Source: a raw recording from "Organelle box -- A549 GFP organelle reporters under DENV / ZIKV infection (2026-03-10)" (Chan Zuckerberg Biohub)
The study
Live A549 human lung adenocarcinoma cells, each well carrying one GFP-tagged organelle marker, were imaged in 3D every 6 hours on a spinning-disk confocal, in two uninfected wells, a Dengue-infected well and a Zika-infected well.

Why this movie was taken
It is one of 16 Zika fields (well D2) filmed with this marker, alongside 16 Dengue fields and 31 uninfected fields, and was not chosen for what it shows. Left panel: GFP-tagged H2BC21, marking chromatin, as a maximum projection that may not span the cells' whole depth (gamma 0.7; the brightest parts can saturate). Right panel: label-free phase of the same field, one plane, reconstructed from brightfield. There are 4 frames, at 0, 6, 12 and 18 h after the first; filming began a few hours after virus was added, and the dose is not given. Scale 0.353 µm per pixel. No channel reports which cells are infected. Cells can move, divide or detach unseen between frames, and bleaching, drift and focus are uncorrected. Fields of one well may overlap and are not independent replicates.

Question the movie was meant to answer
In a well given Zika virus, do the number, shape, position or chromatin appearance of nuclei, and the form of the cells in phase, change or stay the same over 18 h?

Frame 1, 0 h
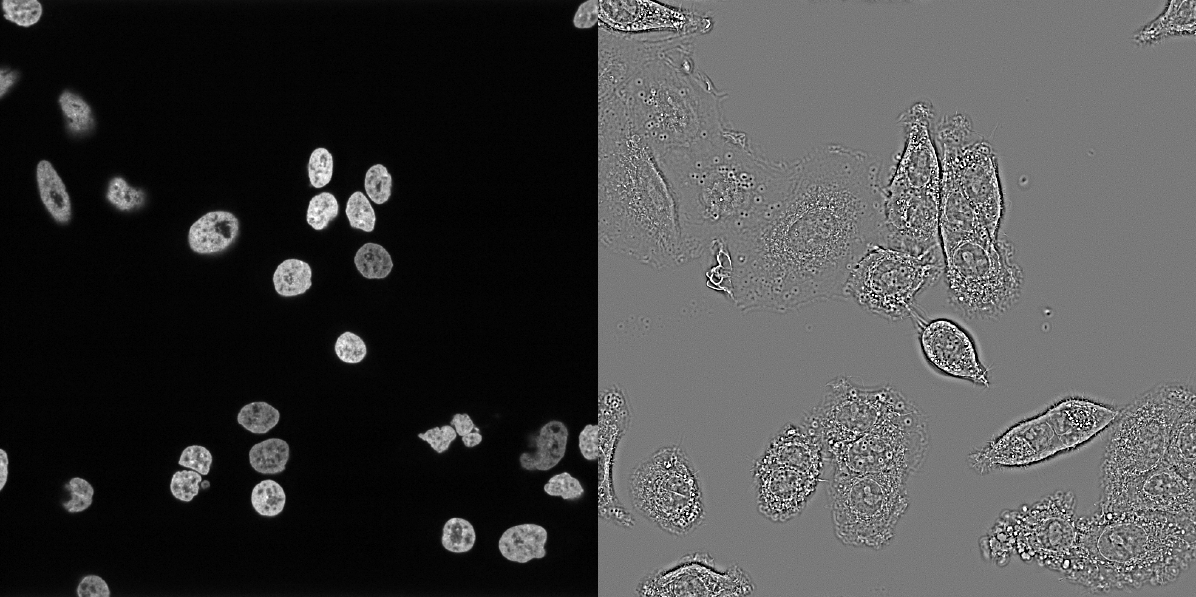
These A549 cells carry GFP-tagged H2B, a core histone built into nucleosomes, so the signal maps packed DNA and leaves nucleoli as dark gaps. Phase shows the rest of each cell: its spread, its edge and its granular cytoplasm. In other work, Zika enters by endocytosis and replicates its RNA on remodelled ER membranes near the nucleus, outside the chromatin (PMC6971992). Any nuclear change here would therefore probably be indirect, through displacement by swollen membranes, a cell-cycle block or cell death. The experiment asks whether such changes appear over 18 h.

A few hours after virus was added, the population looks like living interphase cells. About 29 nuclei, edge ones included and mostly smooth and oval, hold finely mottled chromatin with nucleolar gaps, and none shows mitotic chromosomes. Cells range from broad, thin sheets to compact spindles, alone or in small clusters with open substrate around them.

Some nuclei are already irregular. One spindle-shaped body holds two adjacent, lobed nuclei with a faint line crossing the cytoplasm between them, so it is probably two abutting cells. Another nucleus is kidney-shaped, and a close pair in one cell has a small chromatin body beside it, probably a micronucleus. Faulty divisions in this aneuploid cancer line could explain some of these, so they form the baseline rather than evidence of infection. One cell also has a vesicle-laden, bulging margin, perhaps early stress.

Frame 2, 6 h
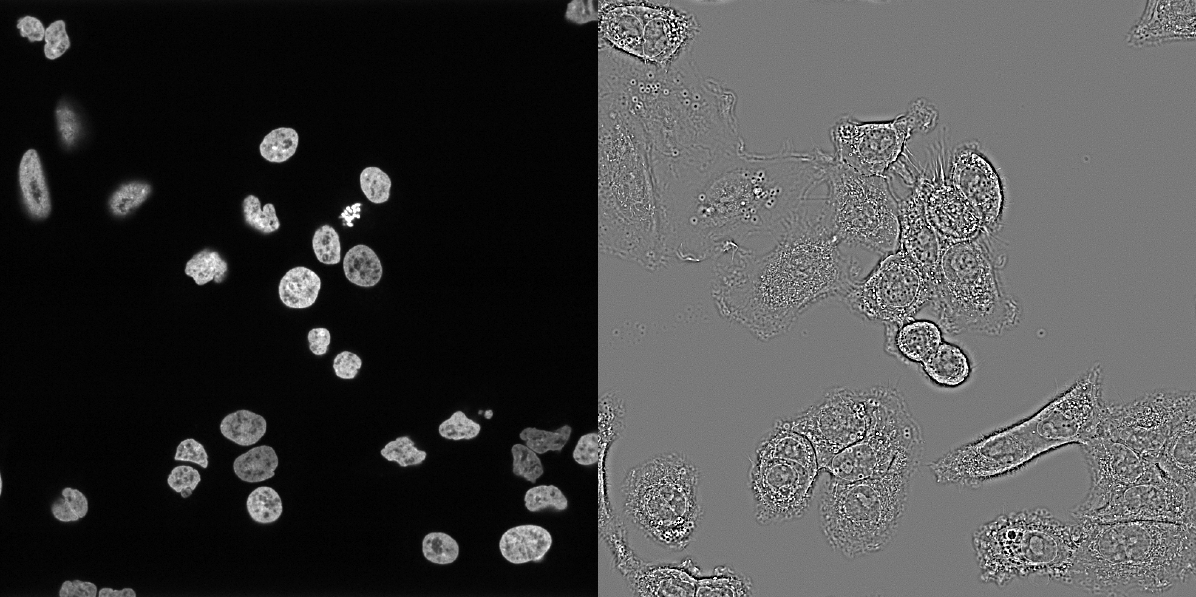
The population is still proliferating, so whatever virus is present has not stopped the cell cycle across this field: visible nuclei rise from 29 to about 33. The tapered cell below the central cluster has become two rounded cells still pressed together, each with a small H2B-marked nucleus, most simply recent daughters. A side-by-side pair at the lower edge probably arose likewise. Where the kidney-shaped nucleus lay, two smaller nuclei now share its unusually dim H2B signal, so that cell has probably divided too. Within the cluster, one rounded, unblebbed cell holds very bright, rod-like clumps of chromatin, probably prometaphase chromosomes, though early apoptotic condensation remains possible.

The broad sheet's very large nucleus (about 265 µm²) appears to have been replaced by two of roughly 155 and 170 µm² in two neighbouring thin cells, one crumpled and one deeply notched. These are most likely daughters whose re-formed nuclei have not yet smoothed out, although cytoskeletal pull could add to the folding.

The spindle's two nuclei have moved from about 11 to 22 µm apart, and tiny chromatin bodies lie beside one of them.

The cell with the bulging margin has flattened at its edge, but several dark, round vacuoles up to about 2.5 µm across now lie beside its nucleus, so some internal membrane compartment is swelling.

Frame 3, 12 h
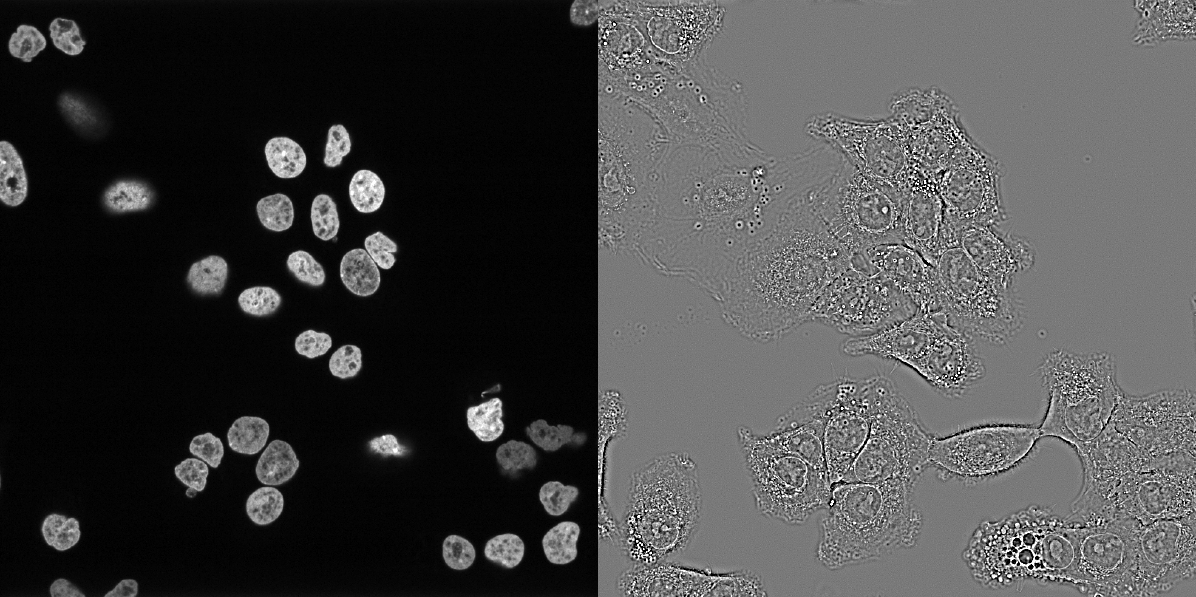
The central cluster has kept dividing and settled back into interphase: its ten nuclei are now twelve, about what two divisions would add. The condensed chromosomes are gone without a shrunken remnant, and two small, indented nuclei in the cluster are plausible daughters, which favours prometaphase over apoptosis. The cluster's largest, strongly H2B-marked nucleus has likewise given way to two smaller ones, and so has a large nucleus at the lower right, as expected of G2 cells completing mitosis. The rounded pair has respread, and its nuclei have enlarged and regained clear nucleolar gaps, as expected in G1.

The crumpled and deeply notched nuclei now have rounder outlines, one of them blurred by focus. Expansion of young daughter nuclei after division explains this better than infection damage.

The spindle's two nuclei now sit in separate bodies joined by a thin strand, which fits two cells drawing apart. One nucleus looks small and bright, though it is partly out of focus. The other has grown and its H2B signal has roughly doubled, so it has probably replicated its DNA; a sliver of chromatin lies beside it.

In the vacuolated cell the dark vacuoles have multiplied from a handful to about fifteen, the largest near 3 µm, beside an intact oval nucleus. Zika can swell ER into vacuoles (PMC6971992), but cells in an uninfected well of this experiment show the same vacuoles at this time, so infection is not needed to explain them.

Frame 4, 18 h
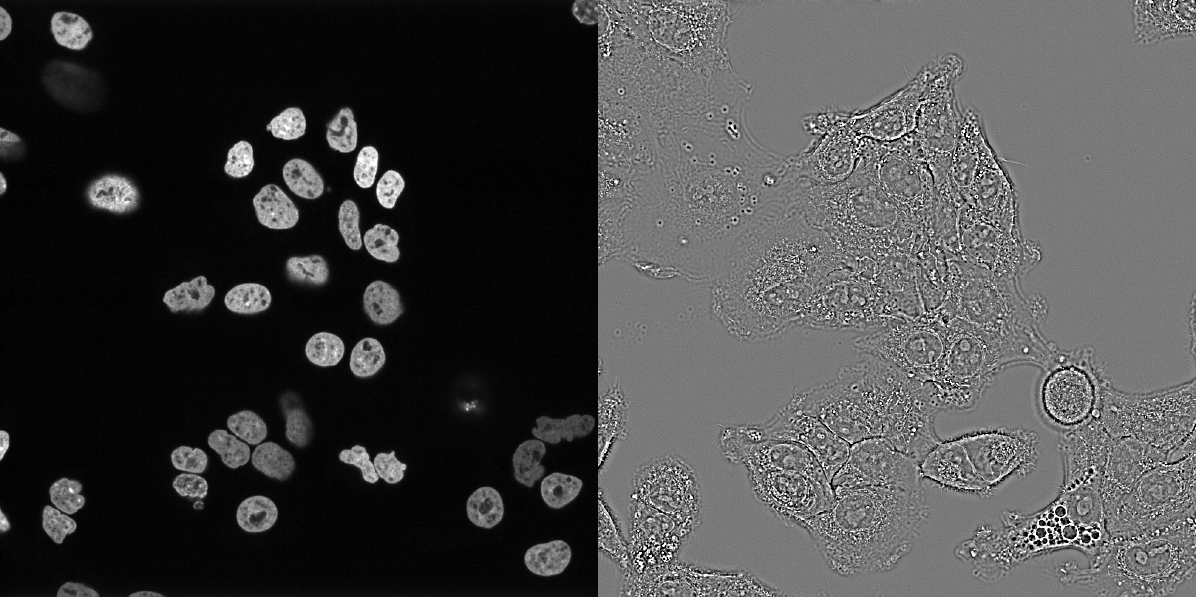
Proliferation continues to 18 h. The central cluster's nuclei rise from twelve to fifteen, with two of its largest nuclei each replaced by a smaller pair. In the lower cluster two dim nuclei have apparently become four, and the cell at the lower left, which had one nucleus, now has two. Unseen divisions explain this most simply, though cells moving in could contribute. Most nuclei keep finely mottled chromatin and nucleolar gaps. Others are lobed or cleft, including one at the cluster's left edge that was rounder before, consistent with crowding and cell pull.

The spindle body now holds two abutting cells with knobbly nuclei, separated by a clear boundary. It probably divided, perhaps imperfectly.

Its former partner, whose nucleus had reached roughly doubled H2B content, has become a smooth, unblebbed sphere about 18 µm across. A few bright H2B clumps lie within it under a faint haze, so it is probably in mitosis with most of its chromosomes above or below the imaged depth; death is less likely but not excluded.

The vacuolated cell has stretched and now holds more than twenty dark vacuoles, spread along it beside an apparently intact nucleus, so vacuolation has not killed it. Without an infection marker, neither the vacuolation nor the odd nuclear shapes can be assigned to Zika, and no field-wide nuclear change appears.

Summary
H2B sits in nucleosomes, so its signal follows DNA through interphase and mitosis, while phase shows the cell body. In other work Zika replicates on ER membranes (PMC6971992), so nuclear effects would probably be indirect. The population kept growing: visible nuclei rose from about 29 at 0 h to 33, 34 and roughly 42 at 18 h, edge nuclei included, although migration may contribute. By 6 h a tapered cell had been replaced by a rounded pair, probably its daughters; the kidney-shaped nucleus and the broad sheet's very large nucleus had each apparently become two; and another cell held condensed, probably prometaphase chromosomes. By 12 h the rounded pair had respread with enlarged nuclei, and the condensed chromatin had given way to interphase nuclei. The largest, most H2B-rich nuclei were often replaced by smaller pairs one frame later, as expected of G2 cells dividing. The central cluster grew from eight nuclei at 0 h to fifteen at 18 h, closing into a tighter sheet. Nuclei that were crumpled or notched at 6 h were probably new daughters, and their outlines were rounder by 12 h. One lower-right cell held dark vacuoles by 6 h, many more by 12 h, and was still attached at 18 h. Another became a sphere by 18 h, probably in mitosis.

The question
Largely answered for this field, not for the virus. Nuclear number increases in every later frame, most clearly by 18 h. Three uninfected fields of the same experiment rose about 1.4 to 1.7-fold, bracketing the rise here. Nuclei shift as cells divide, migrate and crowd. Shape varies from cell to cell, but lobed nuclei already existed at 0 h, and notched young nuclei also round up in an uninfected field. Most chromatin stays mottled with nucleolar gaps, and no field-wide condensation, fragmentation or cell loss appears. In phase, most cells remain spread; vacuolation (6 to 18 h) and the sphere (18 h) are single-cell events, and both vacuolated and rounded mitotic cells occur in uninfected fields too. This fits other A549 work, in which impedance and cell form began to change only around 24 h after Zika was added at a multiplicity of 1 (PMC9431523), though dose and strain are not known here. Whether Zika altered any single cell is not answered: no channel identifies infected cells, the comparison covers few fields, and six-hour gaps hide divisions and deaths.

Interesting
1. The vacuolated cell is probably the one with the vesicle-laden margin at 0 h: its dark vacuoles rise from about five at 6 h to fifteen and then more than twenty. ER or endosomal swelling could explain this (identity fairly sure, cause unknown), and two cells in an uninfected field vacuolated in the same way by 12 h, so it need not be viral. Test by counting such cells in all wells, with ER and endosome markers plus viral-antigen staining.

2. The spindle's two lobed nuclei, probably sister cells, drew apart by 12 h. By 18 h one had probably divided into two cells with knobbly nuclei, and the other, with loose chromatin beside it at 6 and 12 h, had become the sphere. This could be repeated faulty segregation in one lineage. Confidence is moderate for the abnormality, low for the lineage. Test with imaging every few minutes, full-depth stacks and a lamin marker.

3. The close nuclear pair at the lower left, probably in one binucleate cell, remains paired in all four frames with a small chromatin body beside it each time. Its H2B signal did not rise while several other nuclei grew and divided. Failed cytokinesis followed by arrest is possible, but 18 h may simply be too short to see division (low confidence). Test with a membrane marker, a cell-cycle reporter and p21 staining.

